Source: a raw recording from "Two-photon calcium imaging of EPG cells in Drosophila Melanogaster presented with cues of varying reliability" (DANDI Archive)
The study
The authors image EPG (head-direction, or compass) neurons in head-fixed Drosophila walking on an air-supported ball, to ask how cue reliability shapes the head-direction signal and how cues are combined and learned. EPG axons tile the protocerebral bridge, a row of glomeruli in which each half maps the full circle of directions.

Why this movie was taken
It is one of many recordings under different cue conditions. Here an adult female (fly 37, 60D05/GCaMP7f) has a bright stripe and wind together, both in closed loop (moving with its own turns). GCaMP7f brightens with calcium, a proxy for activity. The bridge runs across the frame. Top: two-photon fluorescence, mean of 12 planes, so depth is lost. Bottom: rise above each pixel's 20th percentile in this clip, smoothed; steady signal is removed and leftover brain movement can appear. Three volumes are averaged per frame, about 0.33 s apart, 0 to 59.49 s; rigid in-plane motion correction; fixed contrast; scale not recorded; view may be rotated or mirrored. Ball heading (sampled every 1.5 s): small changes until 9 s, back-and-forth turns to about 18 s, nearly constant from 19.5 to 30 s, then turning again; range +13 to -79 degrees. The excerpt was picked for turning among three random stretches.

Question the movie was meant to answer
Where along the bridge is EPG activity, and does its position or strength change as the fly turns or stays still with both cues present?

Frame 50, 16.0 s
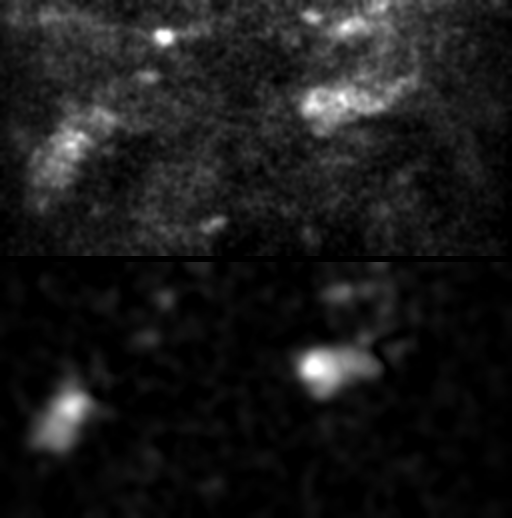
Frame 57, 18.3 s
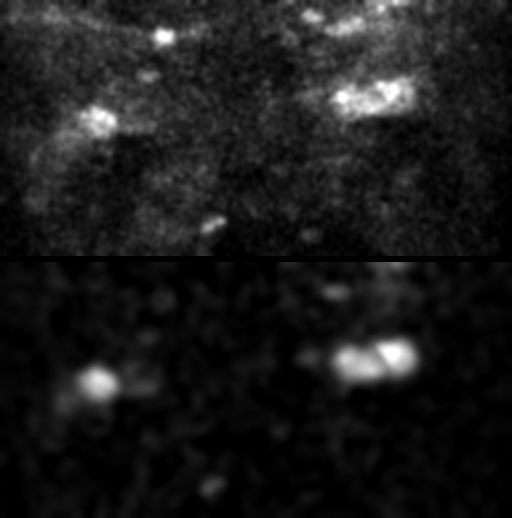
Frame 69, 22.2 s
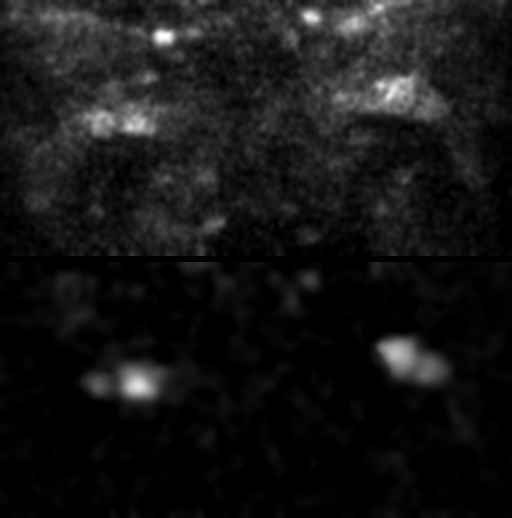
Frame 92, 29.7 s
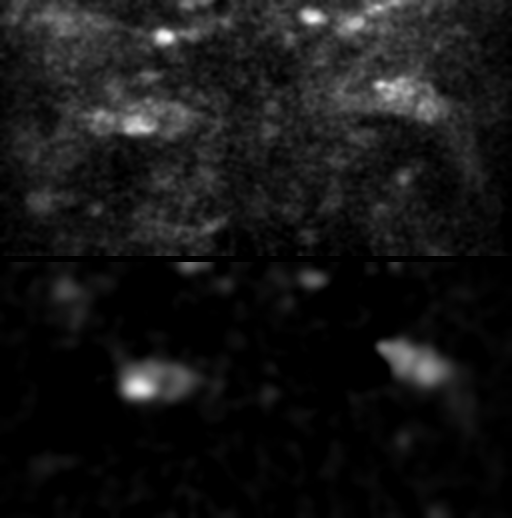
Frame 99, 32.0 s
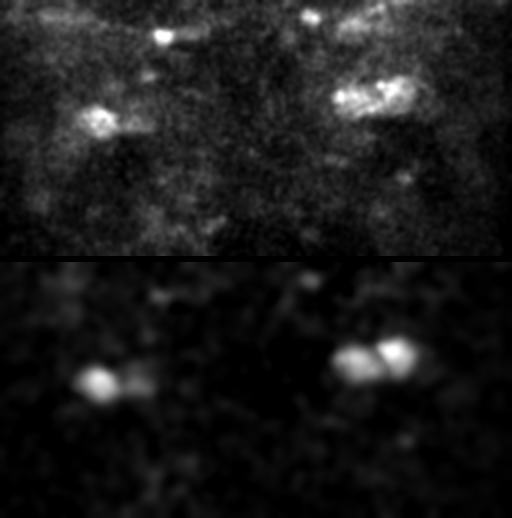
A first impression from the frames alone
Bump creeps past the position its own heading map predicts, and continues in the direction of the last turn, while sampled heading is fixed and both cues are still. Seen: after the 17-18.6 s swing, both copies keep moving the same way. The inner copy goes from its lateral glomerulus to one further out, and its partner moves toward the midline, over about 4-5 s with recorded heading at -78 to -79 degrees. New terminals are recruited, so this is not just fading. By the notes' mapping the error reaches about 25-40 degrees, although scatter elsewhere is only about 6 degrees. Inference: at rest the stripe plus wind do not hold the bump firmly. Residual PEN imbalance, or turning commands that do not move the ball, may push it further in the direction of the last turn. Drift under two redundant cues is worth attention because the cues should anchor well.

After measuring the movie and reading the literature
Fly compass slips while recorded heading stays fixed
In one fly's ten-second pause in turning, the brain activity that marks heading slid roughly 30 to 50 degrees further along over about five seconds and later slid back, although the recorded heading barely changed; whether this is general, and what caused it, is untested.

Several decisive tests could not be run: full-rate heading, forward walking, true cue positions and depth-resolved glomeruli were unavailable. The test that could be run, looking for the same drift in other pauses, came out mostly against a general rule.

A fly's compass neurons keep a bump of activity whose place along the protocerebral bridge stands for heading. In this movie, during one pause in turning, the bump does move. Outside the pause it follows ball heading one for one, with 0.2 s delay and 7.7 degrees of scatter. Inside it, sampled heading stays at -78 to -79 degrees while the bump's error grows from 7 to 57 degrees by 24 s, then stays near 40-50. Both halves of the bridge show it (36 and 46 degrees in a second readout of the same pixels). The size depends on calibration, so I give 30-50 degrees. Glomeruli further along brighten as the earlier ones dim, so it is not fading. Rigid image shift is at most 0.2 pixels, but two landmarks changed brightness and one centroid moved about 1.6 pixels, so a depth change is not fully excluded.

The bump returns as the pause ends, to the offset it had before. Much of the return happens while sampled heading has changed by only 3 degrees, so I cannot say that turning brings it back.

Across all movies, 2 of 6 usable constant-heading bouts show a drift of 45 degrees or more, both in this fly. The second, under the stripe alone, had a weak bump and ended within that movie's ordinary error range, so only one event is clear. The other testable fly drifted +10, +1 and -20 degrees, the middle value after a very large turn. The same fly drifted -2 degrees at 6-9 s, after settling by perhaps 15-20 degrees just before. Two other flies could not test the claim.

My best reading is that, in this event, the ring moved under internal drive while the cues held it weakly. This is inference, at about 50%. Attempted turns and cue error remain open. That the drift continues the last turn fits one clear event and one ambiguous one. The neurons that turn the bump were not recorded.

The source paper excludes immobility from its accuracy measure. The nearest work I opened, Noorman and colleagues, measured bump drift during standing in darkness and found it strongly peaked at zero. What is left as possibly new is one large reversible drift with cues present, which may be a tail event. Full-rate heading and cue traces across many pauses would settle it.

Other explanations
1. Attempted turns, head or body strain, or forward walking not visible in sampled yaw (about 20%). For: the drift continues the turn. Against hidden ball turns: eight consecutive samples stay within 1 deg, including 24 and 30 s. Attempted turns without ball rotation are not excluded.

2. Cue movement or error (about 17%). Wind-nozzle lag or a stripe fault could drag the bump. Against: Methods update the stripe from ball yaw at 372 Hz or faster. The stripe-only event is too ambiguous to exclude wind. No cue trace was available.

3. Depth or non-rigid movement (about 8%). For: the landmark changes in a check and averaging over 12 planes. Against: rigid shift 0.2 px or less; graded, matched shift of both copies in the same ring direction; return to the earlier pattern.

4. Ball tracking loss (about 3%). It would have to undo itself, because the offset is the same afterwards.

5. Calcium lag or fading (about 2%). Lag is 0.2-0.3 s elsewhere, and new glomeruli brighten.

Could processing make it? Three-volume averaging (0.33 s) cannot produce a five-second drift. Baseline choice affects its size in degrees, but raw glomerulus traces show it too. Mean projection could mix depths. The excerpt was chosen for turning, so still bouts are few and unrepresentative; this limits any rate claim.

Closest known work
PMC11537979 (Noorman et al. 2024; opened, passages read): nearest. It compares EPG bump orientation at the start and end of standing bouts over 300 ms, in darkness. Drifts are strongly peaked at zero, with no stereotyped end points. Same: bump drift during standing in the same cells. Left as new: one larger, reversible drift in a stripe-plus-wind session, if cues were truly still; it may simply be a tail event of that distribution.

PMC5440168 (opened): slow bump drift from heading in darkness; occasional drift in P-EN preferred heading.

PMC9729112 (opened): dopamine neurons follow rotational speed and limit plasticity when gaze is stationary; not a test of bump drift at rest.

PMC12724720 (opened): drift in darkness, and poor cue tethering without octopamine synthesis.

PMC10881393 (opened): excludes standing still from EPG/FC2-bar comparison; reports FC2, not EPG, bump drift.

PMC12321575 (source; opened): excludes immobility from accuracy.

PMC4704792 (id from memory): not in the open collection, so not checked.

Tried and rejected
- Calcium lag: 0.2-0.3 s, too short.
- Hidden turns at sampled times: excursions at 24 and 30 s are not matched by heading.
- Rigid image shift: 0.2 px or less.
- Fading alone: new glomeruli rise.
- 'It repeats in a second movie': downgraded; its residual lies within ordinary scatter.
- 'Turning brings it back': downgraded; much of the return precedes any large sampled turn.
- General rule: 4 of 6 usable bouts do not show it.
- Earlier settling in the main movie: the five-disc phase falls from about 30 to 10-15 deg over roughly 4.5-8 s and the two-cycle residual goes from -10 to about -30 deg, with heading near constant. It is flat at 6-9 s (-2 deg), so I do not count it, but it shows smaller offsets occur too.
- Fly 36's 14 s bout includes a brief outlier (range -28 to +87 deg, weak bump), treated as a poor fit.
- Fits for fly 31 and fly 39 were poor (0.70 and 0.60).
- NMF mixed glomeruli; not used.

